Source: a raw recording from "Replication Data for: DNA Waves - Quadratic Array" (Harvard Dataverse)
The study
Cell-free polymer physics. Purified, stained DNA is pushed by pressure through a square array of fixed micropillars and filmed. DNA length, concentration, buffer and pressure vary between recordings. Nothing is alive.

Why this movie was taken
It is one condition of a series, not chosen for what it shows, and may be uneventful. Phage lambda DNA (48.5 kbp), 100 ng/uL in 5x TE with beta-mercaptoethanol (inferred 3%), nominal pressure 1500 mbar; when pressure was switched on or off is unknown. Single-panel widefield fluorescence, 10x, mid-array (inferred). Grey is DNA-bound dye (YOYO-1 per the paper); brightness roughly follows local DNA amount and illumination. Pillars (pitch about 18 µm) and walls are dark. About 1.60 µm per pixel (inferred), field about 819 µm. 225 consecutive raw frames, 21.0 ms apart, exposure 19 ms, from 27.62 to 32.33 s of a 60 s recording. Flow direction along the channel is not recorded, fluid can pass several pillars between frames, and single molecules are not resolved. Contrast is fixed within this movie (gamma 0.8) and not comparable with others.

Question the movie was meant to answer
How is DNA fluorescence distributed among the pillars at this pressure, and does it change over time?

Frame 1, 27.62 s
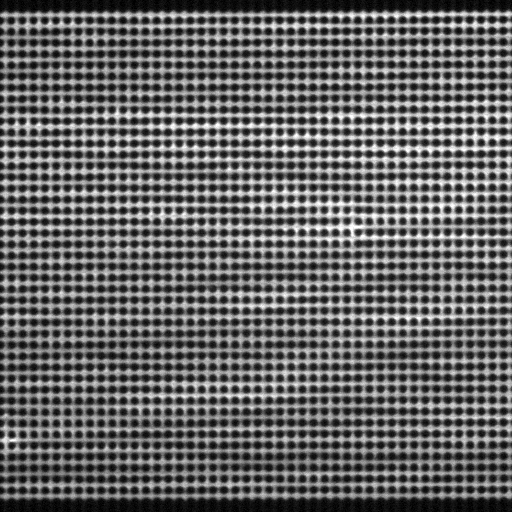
The system is a solution of lambda DNA, near the concentration where coils begin to overlap, being pushed through a square forest of fixed pillars. Each molecule has a contour length of about 16 µm, close to one pillar pitch, but at rest it coils to around a micrometre. Related work puts 400 µg/mL at about four times the overlap concentration (PMC10893274), so at 100 ng/µL neighbouring coils should only just touch. Flow that squeezes past pillars and curves around them can still stretch the molecules, and their recoil can disturb the flow; in more concentrated lambda DNA in similar arrays this makes the flow unsteady and the concentration uneven (PMC10893274). The recording tests whether that happens here at a nominal 1500 mbar.

DNA now fills the whole array, from wall to wall, but not evenly. It forms nearly continuous lanes between the pillar rows along the channel, while the gaps between successive pillars within a row are generally dimmer, as expected if flow runs along the lanes and leaves those pockets sheltered. Some neighbouring lanes differ in brightness over many pillars, and near mid-array a richer patch also extends into the pockets, with a knot at its edge that is probably locally accumulated or entangled DNA. Uneven illumination could explain broad gradients, but hardly such narrow contrasts. One frame cannot show whether these structures travel or stay put.

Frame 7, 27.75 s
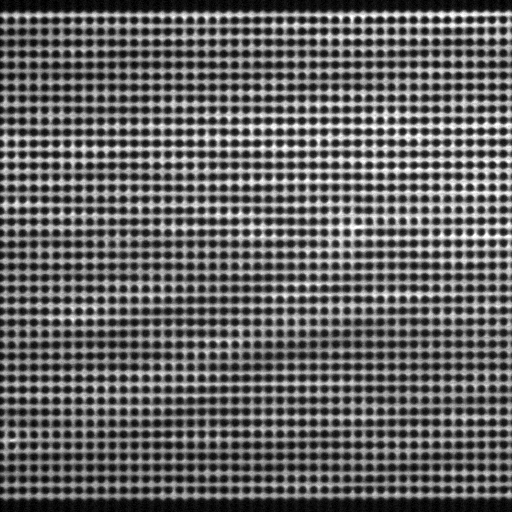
The DNA solution is still flowing and still unevenly mixed. Over about 0.13 s the richer and poorer stretches of lane are rearranged almost completely, while total DNA and the lane-and-pocket layout stay much the same. Pillar geometry therefore probably sets the layout, and passing fluid carries the concentration differences. The patch that filled pockets near mid-array has largely thinned, and a short DNA-rich run has appeared several rows away, beside a DNA-poor stretch. Elastic stretching and recoil could produce such unevenness, but incompletely mixed DNA arriving from upstream would look similar. Because fluid can pass several pillars between frames, these changes give neither flow direction nor speed.

Two compact knots, one at mid-array and one near a side wall, hold their positions while the surrounding lanes change. The mid-array knot is thus not simply part of the patch, as its place at the edge suggested; both are probably DNA tangles or dye-binding aggregates snagged on pillars.

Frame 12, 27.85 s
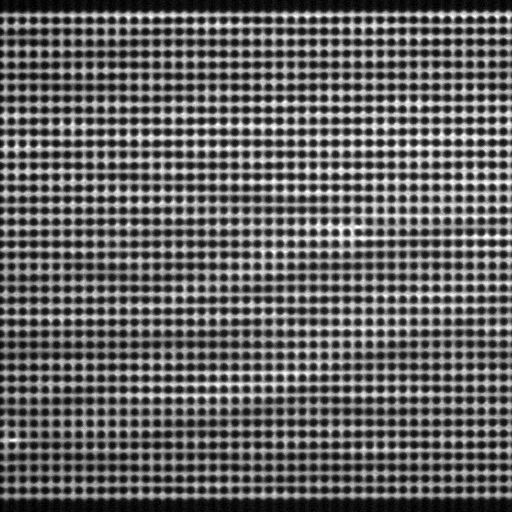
The flow carries DNA-rich and DNA-poor patches along the array. On the side-wall knot's half, the short rich run noted earlier lengthens into an oblique band stepping across many rows. The band and the DNA-poor stretch ahead of it shift along the lanes away from that knot's end. They advance about one to one and a half pillars per frame, roughly 1 mm/s. This tentatively updates the earlier note that no direction could be read, but aliasing could mislead, and a travelling pattern need not move at fluid speed.

The band fills pockets as well as lanes as it goes, so stretched DNA may be pushing fluid across rows as well as along them; unevenly mixed supply remains possible.

Both knots stay fixed, as snagged material should. DNA has newly filled lanes and pockets beside the mid-array knot, on its apparent upstream side, in the last two frames. It could be piling up there or merely passing; two frames cannot separate these.

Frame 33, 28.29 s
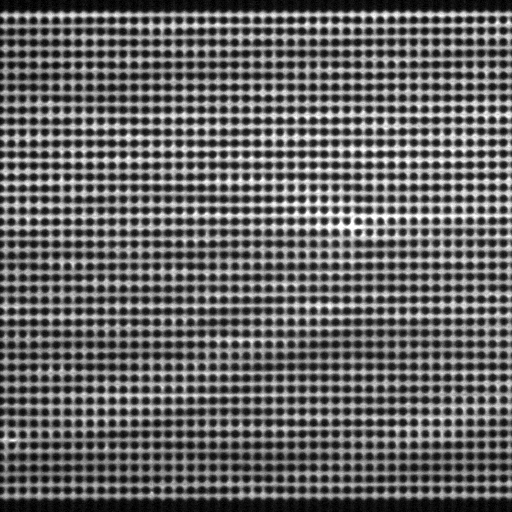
The DNA solution keeps flowing past a snagged obstruction. The mid-array knot holds its place, but the DNA around it comes and goes. Its neighbouring lanes and pockets, rich at 27.85 s, thin within about 0.06 s. Narrow DNA-rich streaks then extend from beside the knot toward its apparent downstream side, in the lane on one flank at 28.00 s and on the other at 28.08 s. DNA next refills the knot's own lane upstream, and by 28.29 s it occupies several rows and their pockets and reaches a few pillars past the knot.

This repeated return favours temporary hold-up over chance passage, though not steady growth. The knot probably slows nearby fluid and entangles or stretches passing molecules, which then slip around it. Rich supply arriving in pulses could contribute, and the sampling is too coarse to establish regular alternation.

Elsewhere, patches have been replaced without lasting enrichment or clearing, and the side-wall knot remains fixed. Unevenness is therefore sustained, with one local site of recurring accumulation.

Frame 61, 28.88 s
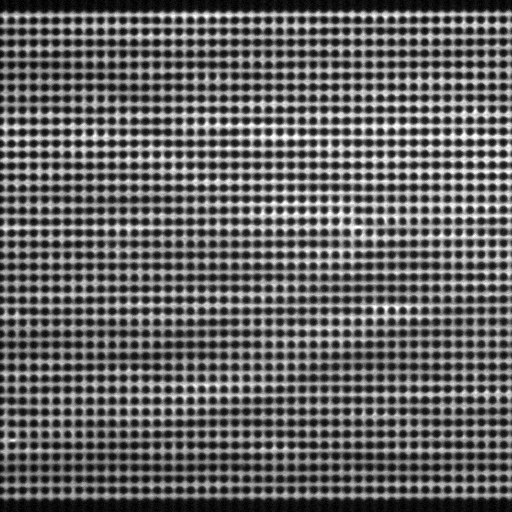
The flow forms two mirror-slanted DNA bands around the mid-array snag. DNA thins around the fixed knot by 28.40 s and refills its lane on the apparent upstream side at 28.48 s. From 28.52 s a strong oblique arm steps in from the far-wall flank and ends beside the knot. It is richest at 28.54 to 28.59 s and fades by 28.65 s, with remnants farther out until nearly 28.8 s. From 28.57 s an opposite-slanted band crosses the side-wall knot's half, advancing roughly 1 mm/s. By 28.88 s rich pockets lie upstream on both flanks of the knot, ending near its pillar column.

That shared edge, and a line of DNA crossing several rows in the same column, suggests the obstruction is wider than the knot. Probably a strand or loose tangle is strung between pillars, slowing DNA across neighbouring lanes. In other square arrays, DNA gathering and shedding in pockets couples laterally into large waves (PMC10893274); these bands may be related, though sheared uneven supply could also slant.

In one recess of the nearer side wall, DNA that has slowly gathered is lost within two frames at about 28.37 s, so a sheltered corner can fill and shed too. The side-wall knot sits at the upstream edge of view, so hold-up behind it cannot be judged. Overall loading shows no clear trend.

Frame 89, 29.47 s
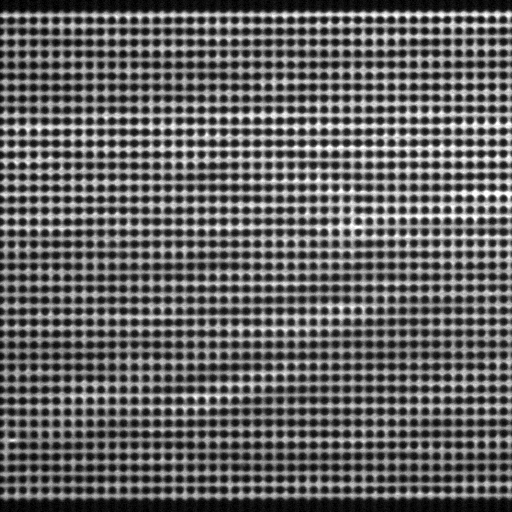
The flowing DNA keeps forming slanted concentration bands as well as streaks along single lanes. On the side-wall knot's half, one rich oblique band takes shape by about 29.05 s and can be followed past 29.3 s. It steps across several rows behind a DNA-poor stretch and advances about one pillar per frame, near 0.8 mm/s. Another rich-poor edge is present by 29.47 s. Shorter rich runs on the far side of the mid-array knot tend to slant the opposite way. No snag is visible in the oblique band, so a knot is probably not needed to create it. Stretched molecules may push fluid sideways between neighbouring pillars, coupling adjacent lanes; sheared, uneven supply could also produce the slant. A band that outlives many frames is a coherent pattern, even though the DNA within it may be exchanged.

The mid-array snag loads and thins repeatedly. DNA fills its upstream lane at 29.07 s, thins, returns briefly at 29.17 and 29.24 s, thins again by 29.30 s and refills at 29.38 s, with no steady interval. At 29.47 s rich pockets again end near its column, supporting a strung-out obstruction. Overall loading shows no clear trend.

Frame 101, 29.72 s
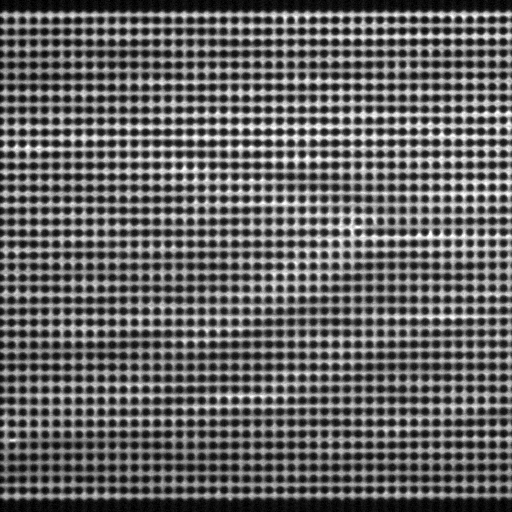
The snag is now holding up DNA together with the slanted bands around it. DNA thins in the knot's upstream lane by 29.60 s, refills it at 29.64 s and spreads over neighbouring rows by 29.68 s. At 29.72 s that lane has partly thinned, and two DNA-rich arms reach back on the apparent upstream side, one on each flank, converging on the knot like a chevron. A narrow rich streak also leaves along the adjacent lane downstream, probably DNA slipping past the obstruction.

The arms slant in opposite directions, as bands on the two sides did before. On the side-wall knot's half, successive patches keep the same slant as they are replaced, so the slant seems more lasting than any one band. Stretched molecules pushing fluid sideways could select two mirror-image slants, with the snag anchoring where they meet. Slower flow on the flanks could also shear a rich patch into a chevron. Overall loading shows no clear trend.

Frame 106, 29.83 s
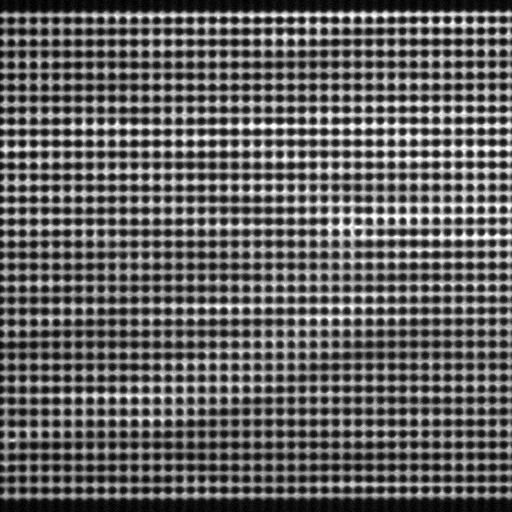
The flow is carrying one slanted DNA band past the snag, and this band can be followed frame by frame. On the side-wall knot's half, the chevron arm seen at 29.72 s lengthens into an oblique band crossing many rows. Its rich segments and the sharp DNA-poor edge ahead of them advance by roughly one to one and a half pillars per frame, just over 1 mm/s, away from the side-wall knot's end. Travel without loss of slant suggests a coherent pattern, whether simply carried with the fluid or an elastic disturbance moving through it. Aliasing could still mislead.

The opposite arm reaches the snag's column by 29.76 s and then disperses, so my suggestion that the snag anchors the chevron now looks weak; the arms probably met there in passing.

The snag itself still loads and leaks: DNA refills its upstream lane by 29.81 s, and by 29.83 s rich pockets extend downstream on the far-wall flank. The streak in the other adjacent lane persists, suggesting sustained escape along that path.

A recess of the nearer side wall, where DNA had again been gathering for about half a second or more, empties within about two frames at 29.76 to 29.78 s. It is the same recess that emptied at 28.37 s, so slow filling and sudden shedding recurs there.

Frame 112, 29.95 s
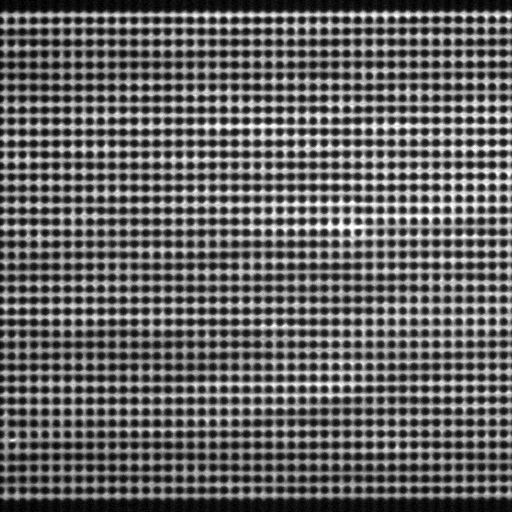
The slanted DNA band travels past the snag and begins to leave view downstream. Its broad trailing part, on the side-wall knot's half, advances about one and a half to two pillars per frame, near 1.5 mm/s, and the DNA-poor stretch ahead leaves with it. By 29.95 s the band has broadened, yet it still slants across several rows. Lanes moving at unequal speeds and sideways exchange between them could both blur it. The pattern has nevertheless stayed coherent for more than 0.2 s since it formed, far longer than the contents of a single pocket, which change within a few frames.

The snag completes another loss and reload. Its upstream lane thins by 29.89 s and the downstream streak weakens. While it is thin, a faint line of DNA remains across adjacent rows in the knot's column, again suggesting a strand strung between pillars. DNA returns by 29.93 s and fills the lane strongly at 29.95 s, about 0.14 s after the previous refill. Temporary hold-up fits, but a rich patch arriving from upstream could contribute, and regular timing remains unproven.

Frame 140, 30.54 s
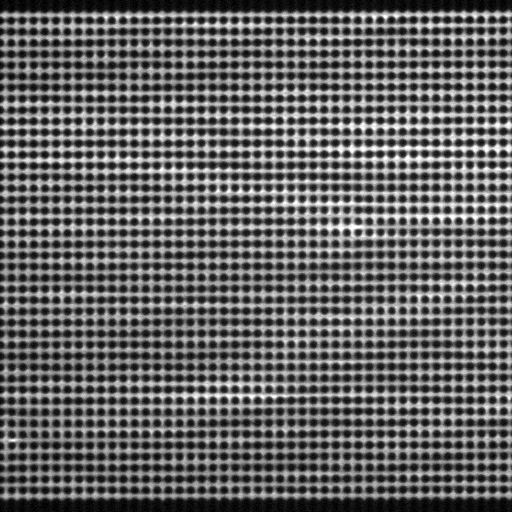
The snag still holds up DNA for a time and then loses it, with no net build-up. Its upstream lane thins through 30.06 s and is nearly back to background by about 30.12 s. DNA reloads it by 30.20 s and the lane then stays loaded, most extensively around 30.31 to 30.37 s, thinning only partly at 30.44 s and after. Downstream streaks appear on the far-wall flank by 30.02 s, the other flank at 30.25 s, and both by 30.44 s, so escape probably does not follow one fixed path or strict alternation. This load lasts over 0.3 s, far longer than the brief ones before it, so the snag has no fixed interval.

Away from the snag, an oblique rich band on the side-wall knot's half advances downstream from about 30.37 s, at roughly 1 to 1.3 mm/s, within the range of earlier bands. On the far-wall side, an opposite-slanted band again reaches the snag by 30.54 s. Recurrence of both slants suggests the flow keeps regenerating them, though uneven supply remains possible. Overall loading shows no clear trend.

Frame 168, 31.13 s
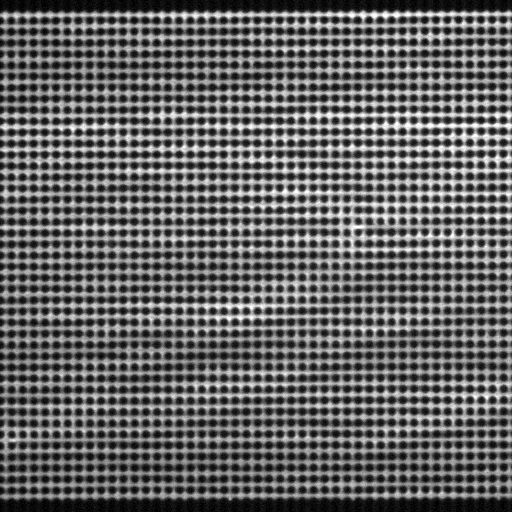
The snag empties, reloads and empties again without net accumulation. DNA leaves its upstream lane by 30.65 s and stays thin there near 30.7 s. By about 30.82 s the lane is full again as an oblique rich band from the side-wall knot's half reaches the snag. The lane thins briefly at 30.87 s and refills by 30.94 s, after the band has gone, so this second load does not need the band. By 31.13 s that lane has emptied, exposing a line of DNA across several rows in the knot's column, which again favours a strand or loose tangle strung between pillars.

Opposite-slanted rich arms again converge near that column at 31.13 s. This recurrence makes chance meeting less convincing than I suggested; the snag may briefly slow arms on both flanks, though it need not create them. A new band on the side-wall knot's half forms about 30.92 s and moves downstream at roughly 0.5 to 1 mm/s.

DNA has been gathering in several recesses of the nearer side wall. Two of them, five pillars apart, lose most of it together at about 31.08 to 31.13 s, while the recess that shed earlier keeps filling. Shedding can thus spread along a wall without reaching every pocket. Overall loading shows no clear trend.

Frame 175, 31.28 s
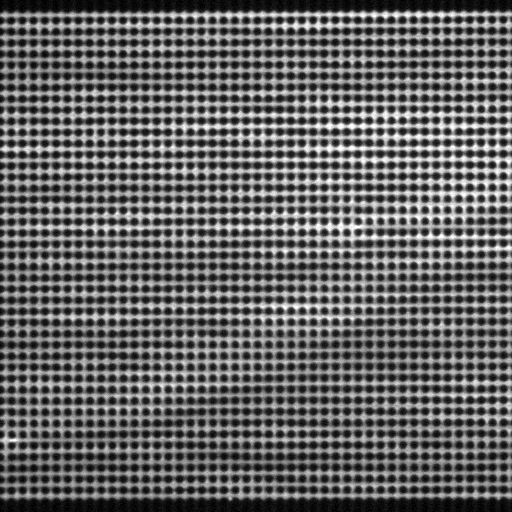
The snag reloads while one slanted DNA band keeps creeping past on the side-wall knot's half. DNA returns around the knot by 31.19 s and strongly fills its upstream lane by 31.26 to 31.28 s. Meanwhile, rich lanes and pockets spread downstream on the far-wall flank, and a narrow streak persists along the adjacent lane on the other flank, so loading and leakage overlap.

On the side-wall knot's half, the compact patch seen before lengthens into a long oblique band with the familiar slant. It shifts only about five to seven pillars in 0.15 s, roughly 0.6 to 0.9 mm/s, similar to several earlier bands. It is the same pattern carried over from the previous interval, so a band can last for more than a third of a second. New DNA may be renewing its trailing side as old DNA leaves ahead, so pattern speed is not a reliable measure of fluid speed.

In the nearer side wall, the recess that did not shed with its neighbours still holds its growing load. Overall loading shows no clear trend.

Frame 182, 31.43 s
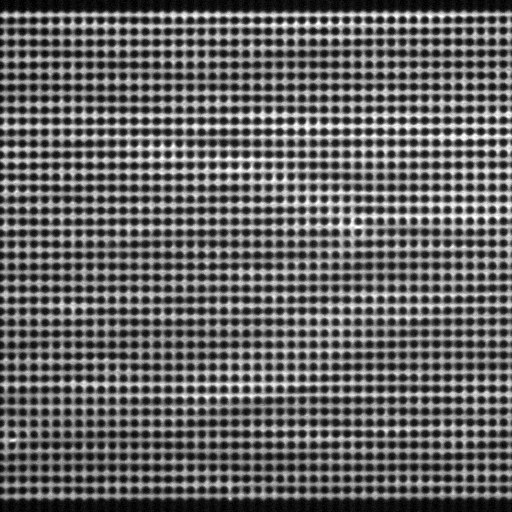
The snag may briefly hold a slanted DNA band in place on one flank. The upstream lane stays rich through 31.32 s but thins by 31.38 s, and the streak along the adjacent downstream lane fades. From 31.36 s an oblique arm steps in from the far-wall side and ends at the knot; it is still there at 31.43 s with little net advance. At the usual band speed, near 1 mm/s, it should have moved roughly four pillars. This fits a short hold, probably by slowed fluid and entangled DNA, although new DNA may be replacing what leaves. A line of DNA in the knot's column again suggests a strung-out obstruction.

On the side-wall knot's half, the long band slows too. Its rich core advances only a few pillars, about 0.4 to 0.6 mm/s, broadens and then weakens, with no visible snag there. A nearly stationary pattern therefore does not by itself prove anchoring; repeated renewal or aliasing could mimic it. Overall loading shows no clear trend.

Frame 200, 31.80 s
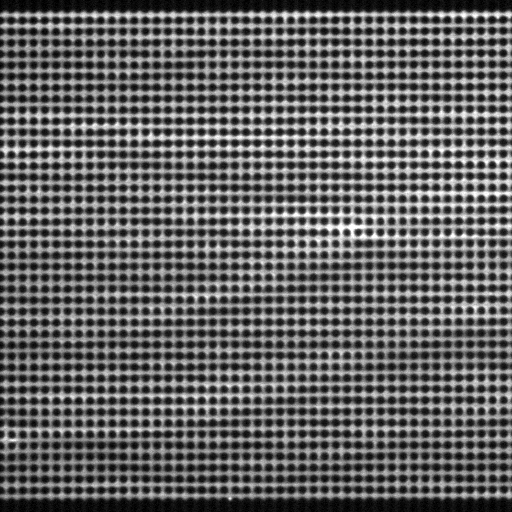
The snag releases the slanted arm it seemed to be holding, then reloads its own lane. By 31.49 s the arm's middle has moved a few pillars downstream, at about 1 mm/s. It steepens against the knot's column by 31.55 s, and by 31.62 s rich DNA lies downstream on that far-wall flank. Any hold was therefore brief, more a slowing than a trap.

DNA refills the knot's lane strongly by 31.74 s and still fills it at 31.80 s, while a streak again leaves along the adjacent lane on the side-wall-knot flank. At 31.68 s, rich pockets several rows from the knot on that flank also end near its column, consistent with a strand strung across rows. An oblique arm now reaches toward the snag on the same flank, so arriving DNA could contribute to the reload.

Farther toward the side-wall knot, same-slanted patches keep replacing one another. Overall loading shows no clear trend.

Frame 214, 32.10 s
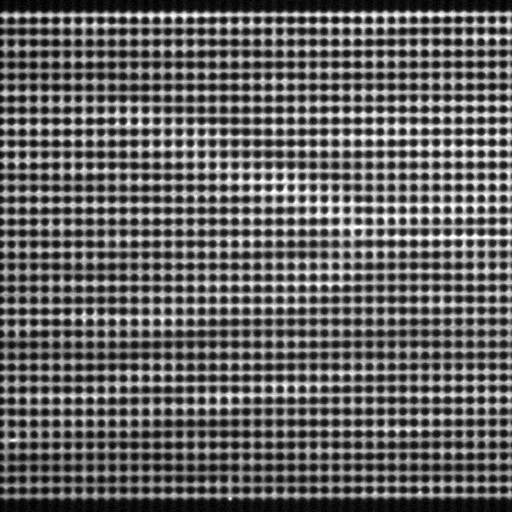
The snag again briefly gathers slanted DNA bands, and this time the longest forms on the far-wall flank. Two rich arms converge near the knot at 31.85 s and are largely lost by 31.91 s. DNA refills the knot's lane by 31.95 s, then an oblique arm builds on the far-wall flank. From 31.99 to 32.10 s its inner end stays near the knot's column, while an outer segment seems to move about three pillars between 32.06 and 32.10 s. Slowed inner lanes and faster outer ones would steepen the arm, though fresh DNA replacing what leaves could look alike.

By 32.10 s the knot's own upstream lane has thinned, yet rich pockets on both flanks still end near its column, again fitting an obstruction wider than the knot. With that cover gone, DNA appears to curl around one pillar, probably a draped tangle. A streak still leaks downstream on the side-wall-knot flank. Elsewhere patches are merely replaced, and overall loading shows no clear trend.

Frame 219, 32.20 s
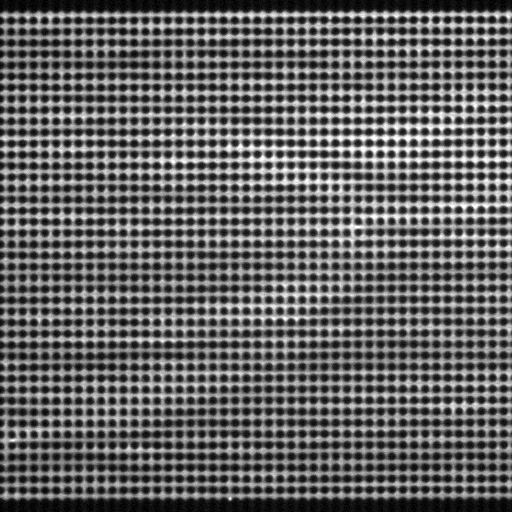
The snag stays lightly loaded while DNA-rich bands form and pass on both flanks. On the far-wall flank the long arm weakens near the knot from 32.11 to 32.16 s, but rich pockets remain farther out along the same slant. By 32.20 s its inner end lies a few rows from the knot, still near the knot's column, with rich DNA continuing downstream. The arm's persistence therefore probably reflects renewal as well as slowing.

On the side-wall knot's half, a slanted band strengthens by 32.16 to 32.18 s. Its rich crest advances only about five pillars in 0.1 s, near 0.8 mm/s, and lies short of the knot's column at 32.20 s. No snag is visible along that path, so the slant again needs no anchor.

The knot's upstream lane gains only a little DNA, and the strong downstream streak on the side-wall-knot flank has faded, consistent with less DNA to release. DNA again outlines the knot's column over several rows, supporting a strung-out tangle. Overall loading shows no clear trend.

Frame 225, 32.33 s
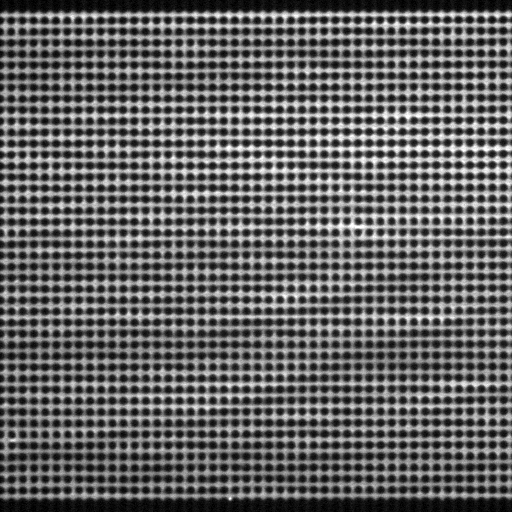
The snag loads and leaks within one or two frames, and the recording ends with no net build-up there. A short DNA-rich stretch appears in the knot's upstream lane at 32.22 s and fades by 32.25 s. The lane fills strongly at 32.27 s, with rich DNA continuing downstream on the far-wall flank, then thins by 32.29 s. A streak then leaves on the other flank while the lane partly refills. These rapid swings show no regular interval between reloads.

On the side-wall knot's half, the patch lingers, then thins by 32.27 s as rich lanes extend past the knot's column. A smaller patch occupies nearly the same place at 32.33 s, showing how renewal can mimic a stationary pattern.

One place does gain DNA. The recess of the nearer side wall that emptied at about 28.37 and 29.77 s now holds its largest load, about twice what it held before either loss. It is probably a sheltered corner that fills slowly and has not yet shed again.

Throughout, pillars set the lane-and-pocket layout while DNA-rich bands come and go within it. Elastic stretching or uneven supply could sustain them; fluorescence alone cannot decide. Overall loading shows no clear trend.

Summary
Pressure drives lambda DNA, near its overlap concentration, through fixed pillars. Flow around pillars can stretch the molecules, and their recoil may push fluid between lanes. From 27.62 to 32.33 s, DNA filled the array from wall to wall. It formed near-continuous lanes between pillar rows, with generally dimmer pockets between pillars. Pillar geometry probably fixed this layout, while the contents of single lanes and pockets were replaced within about 0.1 s.

Much DNA gathered in oblique bands, present from 27.75 s onward and strong at 28.54, 29.83, 31.27 and 32.09 s. Bands on the side-wall knot's half moved away from that knot's end at about 0.5 to 1.5 mm/s, and several lasted 0.25 to 0.5 s. Lane fluorescence also carries a much faster component, perhaps around 10 mm/s, so the bands probably lag the fluid. At that speed each exposure smears lane DNA over several pillars.

A knot snagged at mid-array repeatedly loaded with DNA on its apparent upstream side and lost it without a regular interval. Its lane was full at 29.95 s, thin by 30.12 s, loaded for over 0.3 s from 30.20 s and strongly filled at 31.74 s. On average the lanes on both flanks were enriched just downstream, more lastingly on the far-wall flank, while the knot's own lane was depleted there. Neither this site nor the whole array showed clear net accumulation, but one recess of a side wall did.

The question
The movie shows the distribution clearly: lanes are rich, pockets are mostly dimmer, and transient patches, streaks and slanted bands are superimposed (27.62, 28.54, 31.43 s). The distribution changes continually, but overall loading has no clear trend over 4.7 s; 27.62 and 32.33 s look broadly alike.

This recording alone cannot show what 1500 mbar contributes. In companion recordings, fluctuations in pocket brightness, as a fraction of the mean, are about 4% at 66 mbar (frames averaged in pairs), 10% at 422, 16% here, and 18 to 19% at 2000 and 3000 mbar. Unevenness that grows with pressure favours a flow-driven cause over uneven supply alone, and lambda DNA at higher concentration forms waves in similar square arrays (PMC10893274). Elastic stress itself is not imaged. Speeds remain limited by sampling, and brightness only roughly reports DNA amount.

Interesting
1. The mid-array snag delays DNA over several rows. A line of DNA crosses about six rows in its column through most of the recording. Upstream fluctuations in its lane are among the largest in the array. A knot in the same place appears in the 3000 mbar recording but not at 422 or 2000 mbar, which suggests removable material rather than a pillar defect, if the field is the same. High-magnification imaging, then DNase digestion and re-imaging at the same pressure, would test this.

2. Bands on the two sides of the snag slant in opposite directions (28.54, 29.72, 32.09 s). The slant reverses within a row or two of the knot, but also close to the channel midline. At 2000 mbar, with no knot there, bands form with one slant across the channel, so a snag is not needed for bands, though it may help split them. Lateral coupling of pockets is a plausible cause. Tracer beads, snag-free arrays and a viscosity-matched Newtonian control would help.

3. DNA in one side-wall recess slowly fills and suddenly empties: it is lost within about two frames near 28.37 and 29.77 s, then builds to its highest level by 32.33 s. Two neighbouring recesses empty together near 31.1 s. This resembles the accumulation and shedding of DNA in pillar gaps reported elsewhere (PMC10893274). I am confident of the filling and loss, less of the mechanism; longer, faster, high-magnification recordings would show what triggers shedding.

